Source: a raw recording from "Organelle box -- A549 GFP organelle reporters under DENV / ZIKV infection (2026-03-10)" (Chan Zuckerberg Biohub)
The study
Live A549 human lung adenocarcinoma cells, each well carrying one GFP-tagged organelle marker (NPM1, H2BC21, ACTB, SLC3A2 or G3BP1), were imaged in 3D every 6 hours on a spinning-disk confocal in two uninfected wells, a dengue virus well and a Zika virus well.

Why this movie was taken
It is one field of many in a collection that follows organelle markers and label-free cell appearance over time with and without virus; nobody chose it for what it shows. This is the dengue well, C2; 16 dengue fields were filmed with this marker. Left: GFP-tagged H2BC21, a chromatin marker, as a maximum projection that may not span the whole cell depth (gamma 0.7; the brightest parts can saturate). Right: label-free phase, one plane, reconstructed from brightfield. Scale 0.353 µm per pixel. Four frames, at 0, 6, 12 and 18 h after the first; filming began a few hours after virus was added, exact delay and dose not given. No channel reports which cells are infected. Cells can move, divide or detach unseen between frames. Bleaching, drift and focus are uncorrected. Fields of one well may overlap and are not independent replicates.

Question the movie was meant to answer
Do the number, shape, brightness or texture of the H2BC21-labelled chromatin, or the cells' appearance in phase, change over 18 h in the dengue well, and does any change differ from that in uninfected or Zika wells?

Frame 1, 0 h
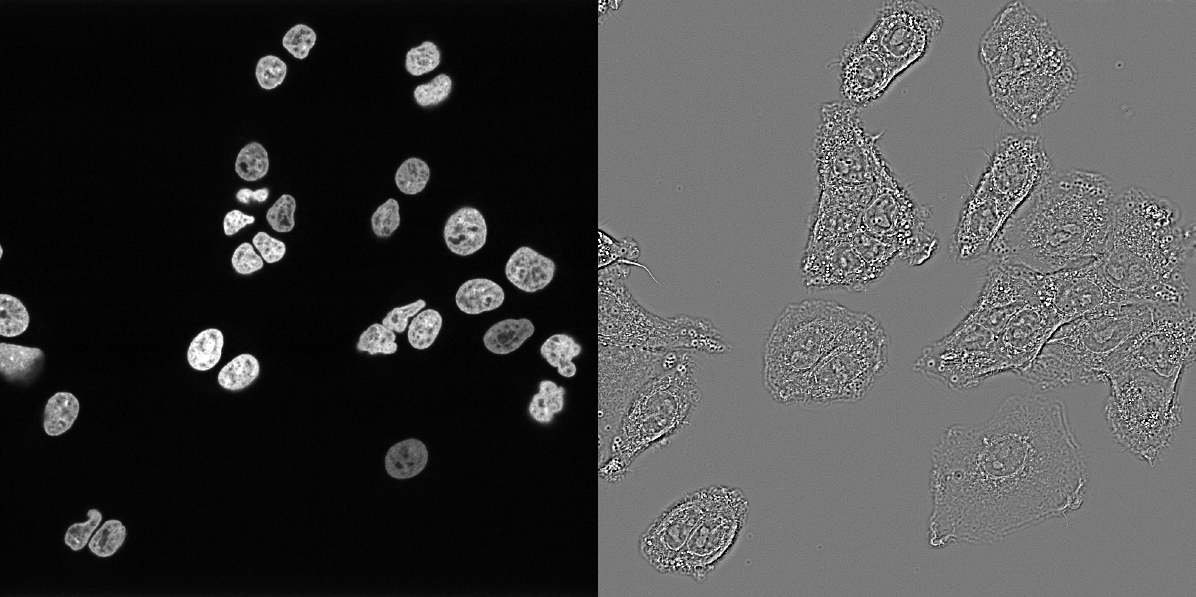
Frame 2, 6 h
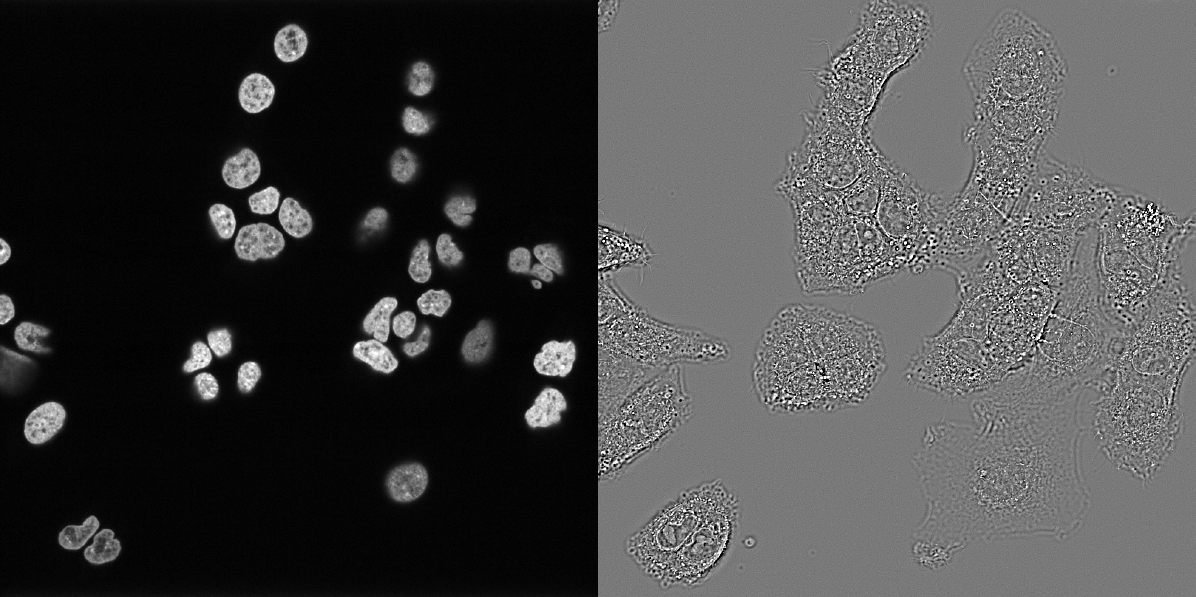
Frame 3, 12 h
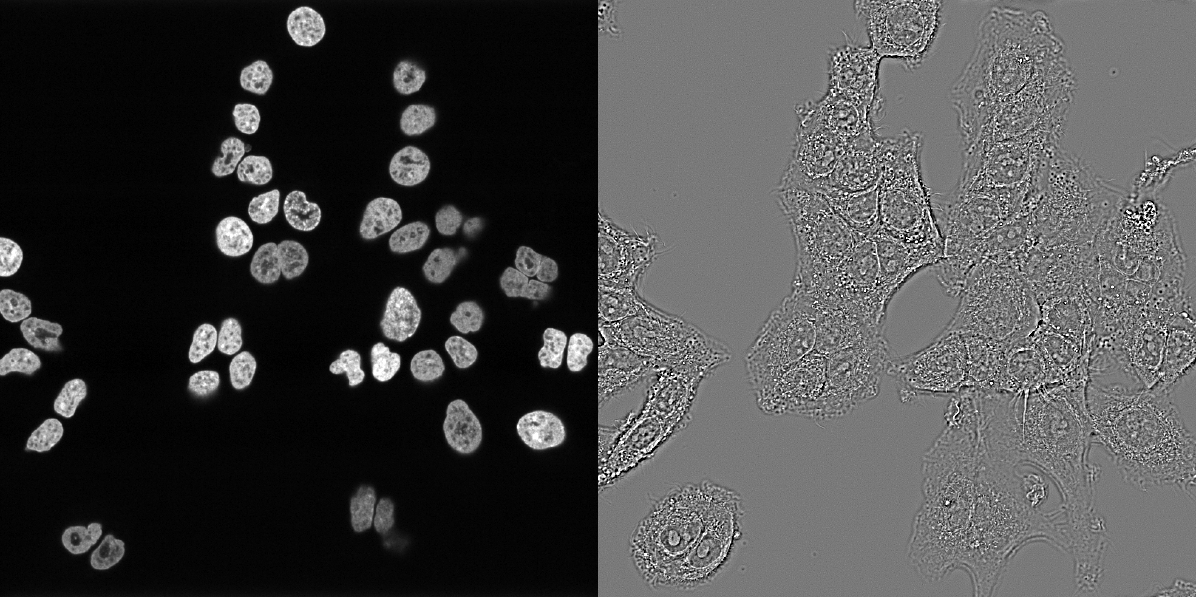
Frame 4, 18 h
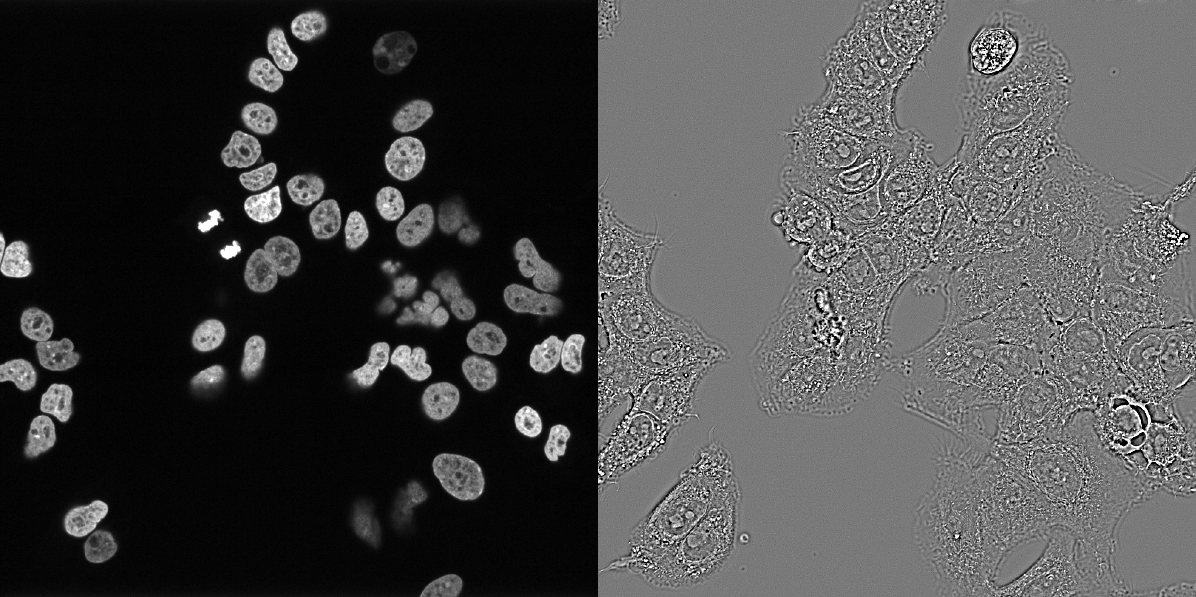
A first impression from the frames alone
Speckled nucleus replaced by two groups of dim, unequal lobes in a cell that stays flat. Seen: a large, finely speckled nucleus at 12 h is replaced at 18 h by many rounded lobes and small fragments in at least two groups, with no rounded cell in phase. The lobes are dim and decondensed. Established: apoptotic fragments are usually compact and bright, while missegregated chromosomes re-form interphase envelopes. Inference: multipolar or failed mitosis, or slippage. The speckle may have been abnormal early condensation that predicted the failure. The nearby unequal nuclei could also contribute lobes.

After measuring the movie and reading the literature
One nucleus becomes two groups of nuclear lobes
In one cell, between two pictures taken six hours apart, a large nucleus was replaced by two groups of small nuclear pieces with a new cell border between them, most simply because the cell divided and sorted its chromosomes badly, though the division itself was not filmed and no link to dengue virus was shown.

The decisive tests, frames through the division and stains for lamin, caspase and virus, cannot be run on this record; what follows rests on one event in one field. In this dengue-well field a large nucleus at 12 h is gone at 18 h, and two groups of small, dim, rounded chromatin bodies occupy its place. The parent covered 212 µm2 and had the second-highest projected histone signal of 40 nuclei in its frame. One group comprises three pieces, the other a multi-lobed mass. Together they hold 0.73 to 0.78 of its signal, less than the 0.89 kept by one normal division nearby. The archive's projection may miss depth, so it could produce part of that loss and the dimness, but hardly the separate sharp pieces.

Which bodies belong together was tested by enumeration. All six signal-compatible assignments make this nucleus the one that divided, but three pair the multi-lobed mass with a third lobed pair instead. Position favours the two groups described. Phase agrees: a border between them is new at 18 h, while the border to the third pair was already there at 12 h. A cruder straight-line test missed the new border.

So nothing shows that one cell stayed flat. I infer that it rounded, divided and re-spread in the unseen six hours, leaving two cells with fragmented nuclei. That favours missegregation with cytokinesis over slippage; spindle geometry and cause are untested. Apoptosis is weaker, because the bodies are dim and the cells above them intact.

The speckle is unremarkable: between the 48th and 87th percentile on four texture measures, one of which ranked an obvious prophase first. It gives no warning of failure.

Is it dengue? A second nucleus in this field seems to give three pieces and a fragment between 0 and 6 h, and another dengue field has persistent lobed pairs. Yet milder lobed daughters follow single nuclei in both uninfected movies, and the full form appears in none of five other movies. An automated count that seemed to favour dengue was mostly segmentation error.

The record has no paper. Small, relaxed nuclei and multinucleated cells after abnormal mitosis were filmed in HeLa H2B-GFP cells (PMC2851613). DENV-2 has been reported to increase multipolar spindles in HeLa (PMC5303270), which keeps a viral contribution possible. The event itself is of an ordinary known kind in a cancer line.

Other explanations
Mitotic slippage or cytokinesis failure in one cell (about 10%): for - many pieces, no rounding seen; against - new border between A and B. It could be a neighbour's edge or a fold.
Lobes from several neighbours, or B and C as sisters with A from the budded neighbour (about 12%): for - fits total signal as well (3 of 6 assignments), cells move; against - larger displacement, and the B/C border was already present at 12 h.
Apoptotic or other nuclear fragmentation (about 5%): for - pieces of several sizes, signal lower; against - dim lobes, flat intact cells in phase. No caspase marker.
Projection or focus artefact (about 3%): could lower lobe signal and dim them; does not easily make separate sharp pieces.
Dengue as cause: separate and untested; lobed daughters occur in both uninfected movies, and there is no infection marker.
Speckle as a predictor: not supported (48th-87th percentile).

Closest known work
Nearest: PMC2851613 (opened in passages): time-lapse of HeLa H2B-GFP under low hydroxyurea; multipolar mitoses made multinucleated cells (29/39 tripolar, 16/16 tetrapolar) and small nuclei, and lagging-chromatid micronuclei had relaxed chromatin. Same: histone reporter, unequal small decondensed nuclei after faulty mitosis. Differs: HeLa, drug, division seen directly. Left as new: only one unfilmed A549 example in a dengue well, no new principle.
PMC5303270 (opened): ZIKV, and DENV-2 in HeLa, raise centriolar foci and multipolar spindles over mock. Differs: fixed HeLa, spindles stained, not A549 daughter nuclei.
PMC2289843 (opened in passages): multipolar cancer-cell mitoses distribute chromosomes near-randomly and unequally. Differs: no virus, other lines.
PMC3071733 (opened in passages): chrysotile and multipolar mitosis in lung carcinoma HK2 cells; multinucleated, micronucleated, aneuploid cells. Differs: asbestos.
PMC5180086 and PMC13325660: search results only.

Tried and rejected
Small-piece count (<40 µm2) per movie: 5 of 159 main, 3 of 95 DENV_11, 13 of 210 DENV_8, 3 of 212 uninfected, 2 of 127 Zika. Inspection showed most hits were dim or out-of-focus nuclei cut by segmentation; the apparent dengue excess is rejected, though a few true micronuclei were in the main movie and DENV_8. A+B+C sums to 920/869 = 1.06 of the parent, but leaves the neighbour at 442,263 without a product. Straight-line border test negative, replaced by a path test after the border was seen to be bent; the endpoints were chosen by eye. Tracing the parent back to 6 h was ambiguous. A first script failed on syntax.

